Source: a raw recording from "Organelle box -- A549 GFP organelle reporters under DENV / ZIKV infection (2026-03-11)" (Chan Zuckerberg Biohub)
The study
Live human A549 lung adenocarcinoma cells, each well carrying one GFP-tagged organelle marker (MAP1LC3B, LAMP1, PNPLA2, RPL36, EDC4 or GOLGA2), were imaged in 3D every 6 h on a spinning-disk confocal, in two uninfected wells, one Dengue virus well and one Zika virus well per marker as shown here for RPL36.

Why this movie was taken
It is one of many fields collected to compare organelle markers over time with and without infection; it was not chosen for what it shows. This field is from the Zika virus well D4. Left: GFP-tagged RPL36, a marker for ribosomes, as a maximum projection that may not span the whole cell depth, shown with gamma 0.7; the brightest parts can saturate. Right: label-free phase, one plane, of the same field. Scale 0.353 µm per pixel. There are only 4 frames, at 0, 6, 12 and 18 h after the first; filming began a few hours after virus was added, and the dose is not given. No channel reports which cells are infected. Cells can move, divide or detach unseen between frames. Bleaching, drift and focus are not corrected. Fields of one well may overlap and are not independent replicates.

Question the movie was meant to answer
Do the RPL36 signal, its distribution in the cells, or the cells' number and shape change over 18 h in a Zika-exposed well, and does any change differ from that in uninfected or Dengue wells?

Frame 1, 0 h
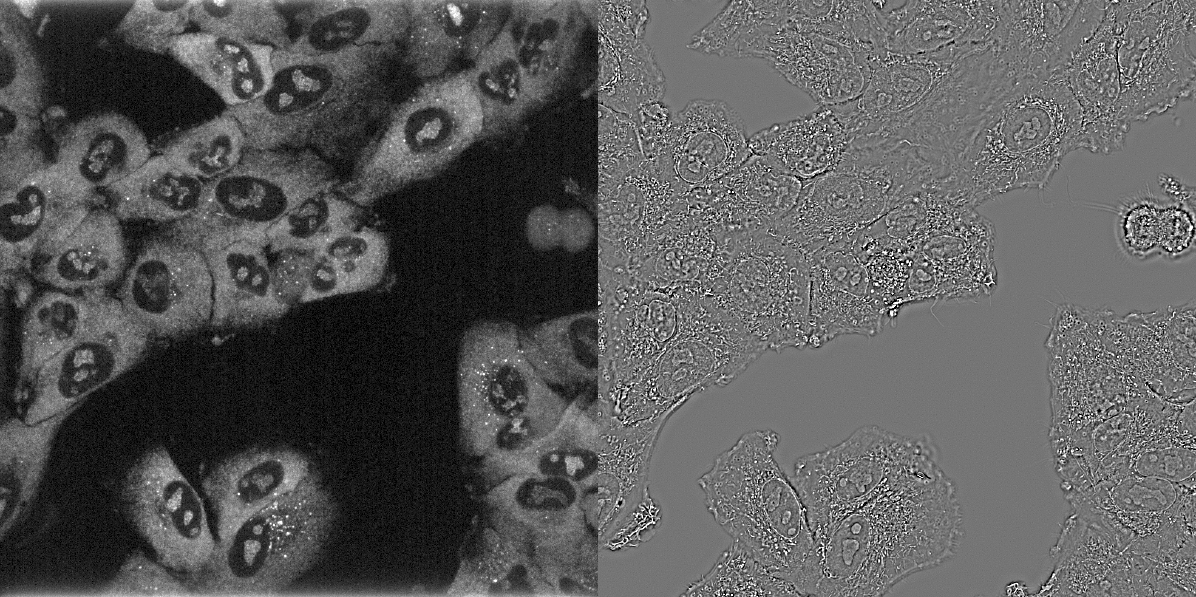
These A549 cells are making and using ribosomes, and RPL36, a protein of the large subunit, marks both ends of that path. RPL36 is made in the cytoplasm, imported into the nucleus and built into pre-60S particles in nucleoli, which are then exported to translate mRNA. Here RPL36 fills the cytoplasm and the one to several nucleoli of each nucleus but leaves the nucleoplasm dark, as expected if subunits cross it quickly and few accumulate there. Nucleolar signal varies between neighbours, perhaps with differences in ribosome production or in the depth captured.

Some cells also hold bright puncta beside the nucleus, densest in one cell of the small island. These could be lysosomes holding tagged protein, aggregates or autofluorescent granules; the marker alone cannot say.

The cells form flat epithelial sheets with open gaps, and phase shows spread, granular cytoplasm. One rounded pair in a gap has diffuse RPL36 and no clear nucleoli, which suggests daughters finishing division, although detaching cells could look similar.

Zika virus carries no ribosomes, so its RNA genome must be translated by the host's, largely at the ER. The experiment asks whether this burden alters RPL36 or cell survival. Hours after exposure, I see no widespread damage, but nothing identifies infected cells.

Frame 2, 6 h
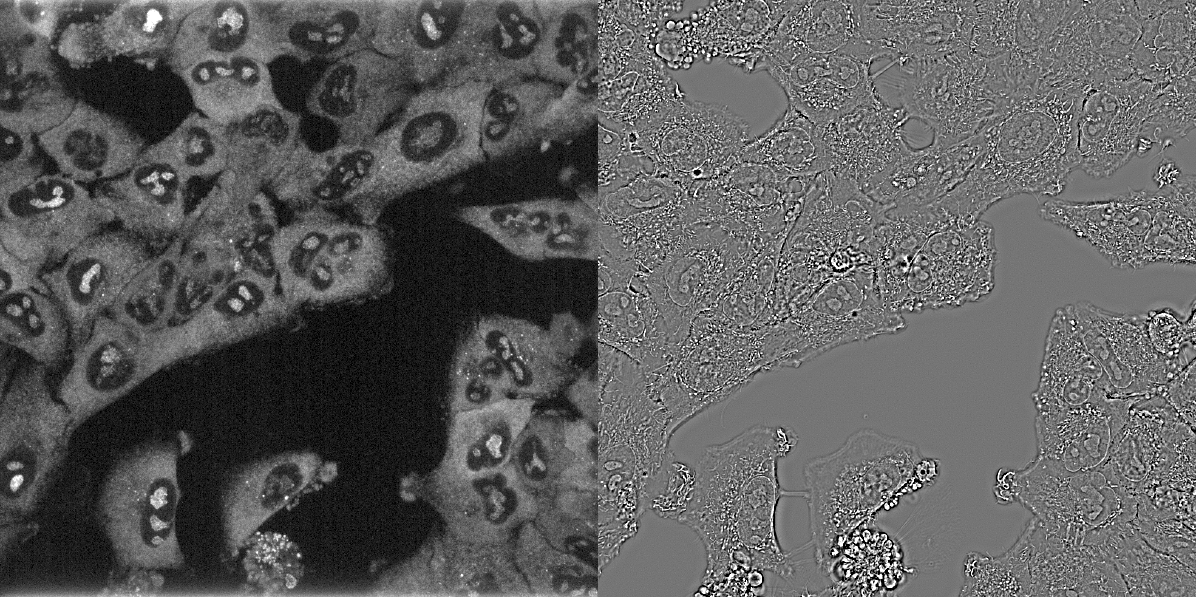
At least one cell of the small island has probably begun to die. Where its puncta-rich cell lay spread, there is now a rounded, blebbing body packed with bright RPL36 puncta, most likely that same cell. Blebbing suggests apoptosis, in which actomyosin contracts the cortex, though death was not tested. Its two neighbours stay spread with intact nuclei, and a few other blebbed clusters have appeared at cell edges. Zika could be the cause, but an already stressed cell could die without infection.

The sheet meanwhile advances: cell-free area falls from about 25% to 17% of the field. In the gap, the rounded pair is replaced by spread cells with clear nucleoli. If these are the same cells, they support the division reading, since daughters reassemble nucleoli as rRNA transcription resumes after mitosis.

Many surviving cells show slightly brighter nucleolar RPL36 relative to cytoplasm. Uninfected fields show the same rise over these six hours, so it need not involve virus; assembly, export, captured depth or bleaching could all contribute. Beside the gap, two cells instead have faint nucleoli in uneven, fragmented-looking nuclei. Cytoplasmic RPL36 persists, so there is no widespread ribosome loss.

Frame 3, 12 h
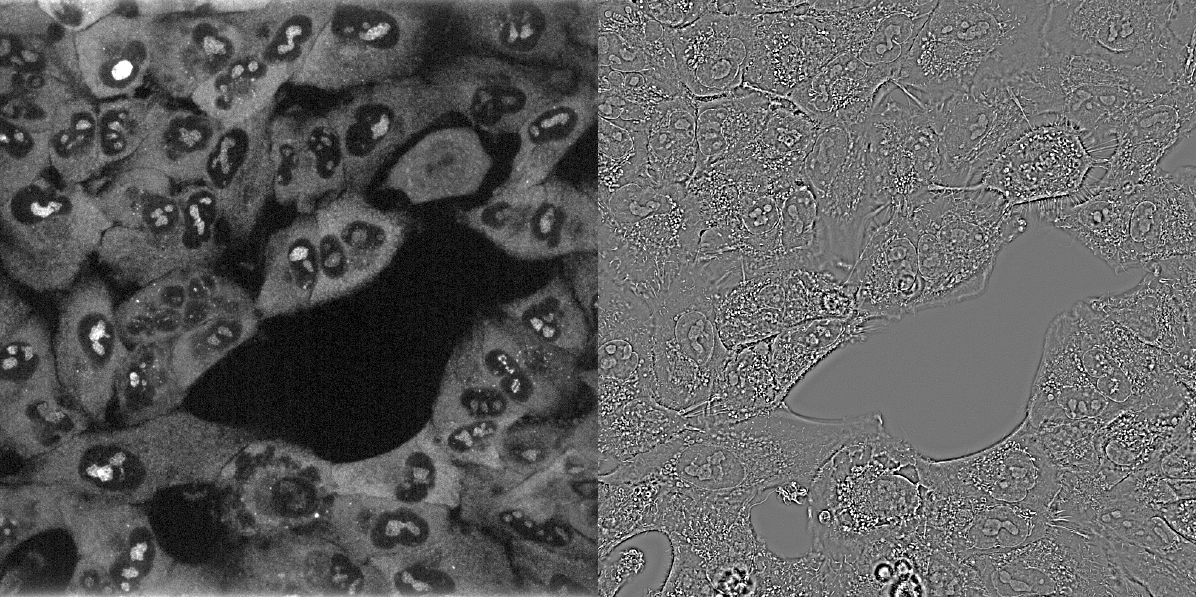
The sheet is closing its gap, so most cells here can still spread and probably crawl. Cells now bridge what separated the small island from the sheet, and cell-free area has halved to about 9% of the field. Division may also add cells: where a large spread cell lay above the hole, a cell has pulled in its edges, leaving retraction fibres, and RPL36 fills it without a dark nucleus or nucleoli. This fits mitosis, when the envelope breaks down and nucleoli disperse; uninfected fields contain similar cells.

The puncta-packed body is no longer visible in RPL36, but phase still shows two blebbed bodies along the lower margin. One lies near its former place, so the remains may persist above the captured depth or have lost their signal.

Beside it, a cell with faint nucleoli, probably a surviving neighbour, has dark patches in its outer cytoplasm and a dimmer zone against its nucleus. The patches may be vacuoles excluding ribosomes. Zika can cause ER-derived vacuoles in other cells (PMC6971992), but stress or overlapping blebs could look similar. Left of the hole, several round profiles with faint nucleoli crowd one area, perhaps fragmented nuclei or vacuoles.

Many neighbours keep bright nucleoli and cytoplasmic RPL36. Whether these cells are infected remains unknown.

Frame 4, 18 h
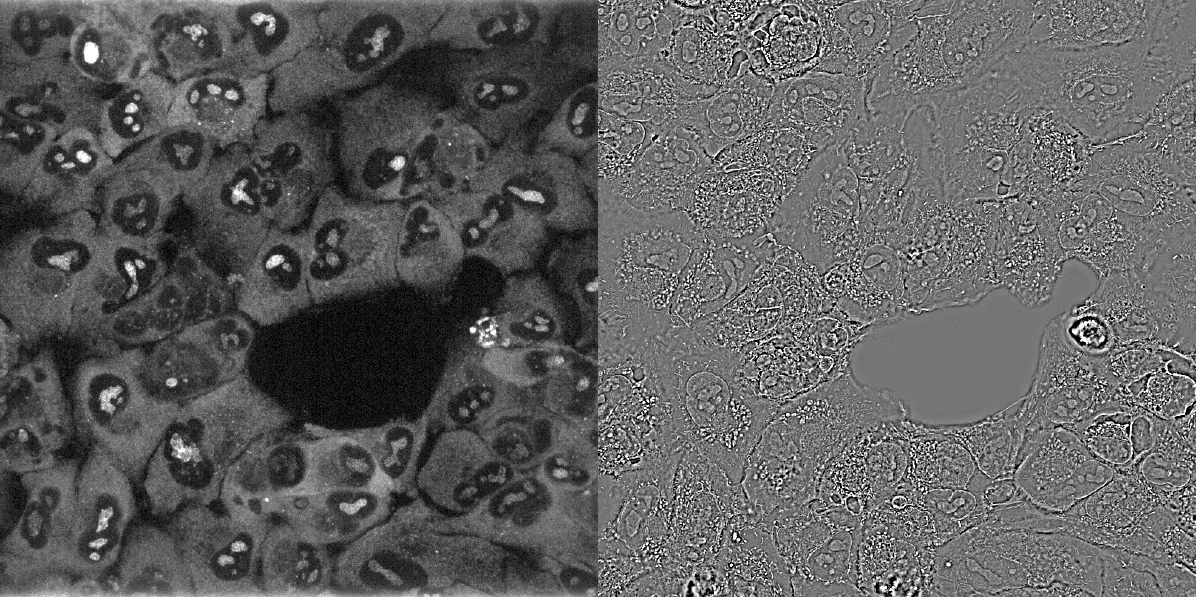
Many cells are now reorganising the cytoplasm beside the nucleus. Rounded zones roughly 10–15 µm across, dimmer in RPL36 than the surrounding cytoplasm, sit against indented nuclei, often where phase shows dense granules. They were clear in 7 of 20 nuclei sampled here and in none from one Dengue and two uninfected fields, though a few uninfected cells had small, faint ones. In A549 cells Zika replication membranes cluster on one side of the nucleus (PMC13288479), and ribosomes are generally missing from vacuolar ER in some Zika factories in glioblastoma cells (PMC8435300). These zones are therefore probably viral factories, but a Golgi or lysosome-rich region could look similar.

Damage has spread. Rounded or vacuolated cells appear near the upper margin and right of the hole. The cell patched at 12 h was probably followed by a smoother one with fewer exclusions. Above the hole, a cell with dark patches lies where the mitosis-like cell was, so finished division there is uncertain. A compact body packed with RPL36 puncta at the hole's edge is probably a dying cell or its remains.

The sheet still closes its gaps, to about 4% of the field. Most cells keep cytoplasmic RPL36 and clear nucleoli, so ribosomes are not broadly lost.

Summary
RPL36 enters nucleoli, joins pre-60S particles and leaves with them to translate in the cytoplasm, so the tag reports both ribosome assembly and the working pool. At 0 h both sites are filled in nearly all cells, with open gaps in the sheet and a rounded pair that was probably dividing. By 6 h, spread cells with nucleoli occupy that pair's area, and a blebbing body packed with puncta has replaced a puncta-rich cell, probably through death. Through 18 h the epithelium closes its gaps by spreading, probably helped by crawling and division; cell-free area falls from about 25% to 4%.

At 12 h one cell has dark cytoplasmic patches. By 18 h many cells hold a rounded, RPL36-poor zone against the nucleus, several are vacuolated or rounded, and a second puncta-packed body appears. The retracted cell at 12 h looked mitotic, but a patched cell lies at its place at 18 h, so a stressed cell that re-spread is also possible.

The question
RPL36 changes in level and distribution, but only part of the change looks specific to the Zika well. Cytoplasmic signal falls about 20% while the median nucleolar-to-cytoplasmic ratio rises from about 1.45 to 1.9. Two uninfected fields show similar ratio rises (1.35 to 1.8 and 1.4 to 1.75), as does a Dengue field (1.5 to 1.9), so this needs no virus; bleaching, focus and thinner spreading could contribute. Uninfected and Dengue fields close their gaps too.

The perinuclear zones differ: clear in 7 of 20 sampled nuclei here at 18 h and 2 of 12 in another Zika field, but in none of 54 from uninfected and Dengue fields or 16 here at 0 h. Large vacuoles also appear in two other Zika fields and not clearly in the two uninfected ones. Scoring was by eye, fields are few and infection is unmarked, so Zika is the probable cause, not a demonstrated one.

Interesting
1. The perinuclear zones probably are viral factories that concentrate ER and displace ribosomes. Perinuclear Zika compartments and viral RNA rise from about 16 h after infection (PMC10754076), which fits zones becoming widespread late in filming. Golgi or lysosome clusters are the main alternative. Confidence moderate. Test with dsRNA, NS3, ER and Golgi labels.

2. Dark, round patches exclude RPL36 in a few cells at 12 and 18 h, and may partly reverse in the first. They could be ER-derived vacuoles, macropinosomes or gaps between blebs. Moderate confidence in the patches, low in recovery. Test with ER and membrane markers, Zika envelope staining and faster imaging.

3. Left of the hole, nuclei with faint nucleoli look fragmented at 6 h and become a crowd of small round profiles by 12 and 18 h. This could be a multinucleate cell, vacuoles, overlap or dying nuclei; an uninfected field also holds multi-profile nuclei, but with clear nucleoli. Low confidence. Test with DNA, lamin and membrane labels in 3D.

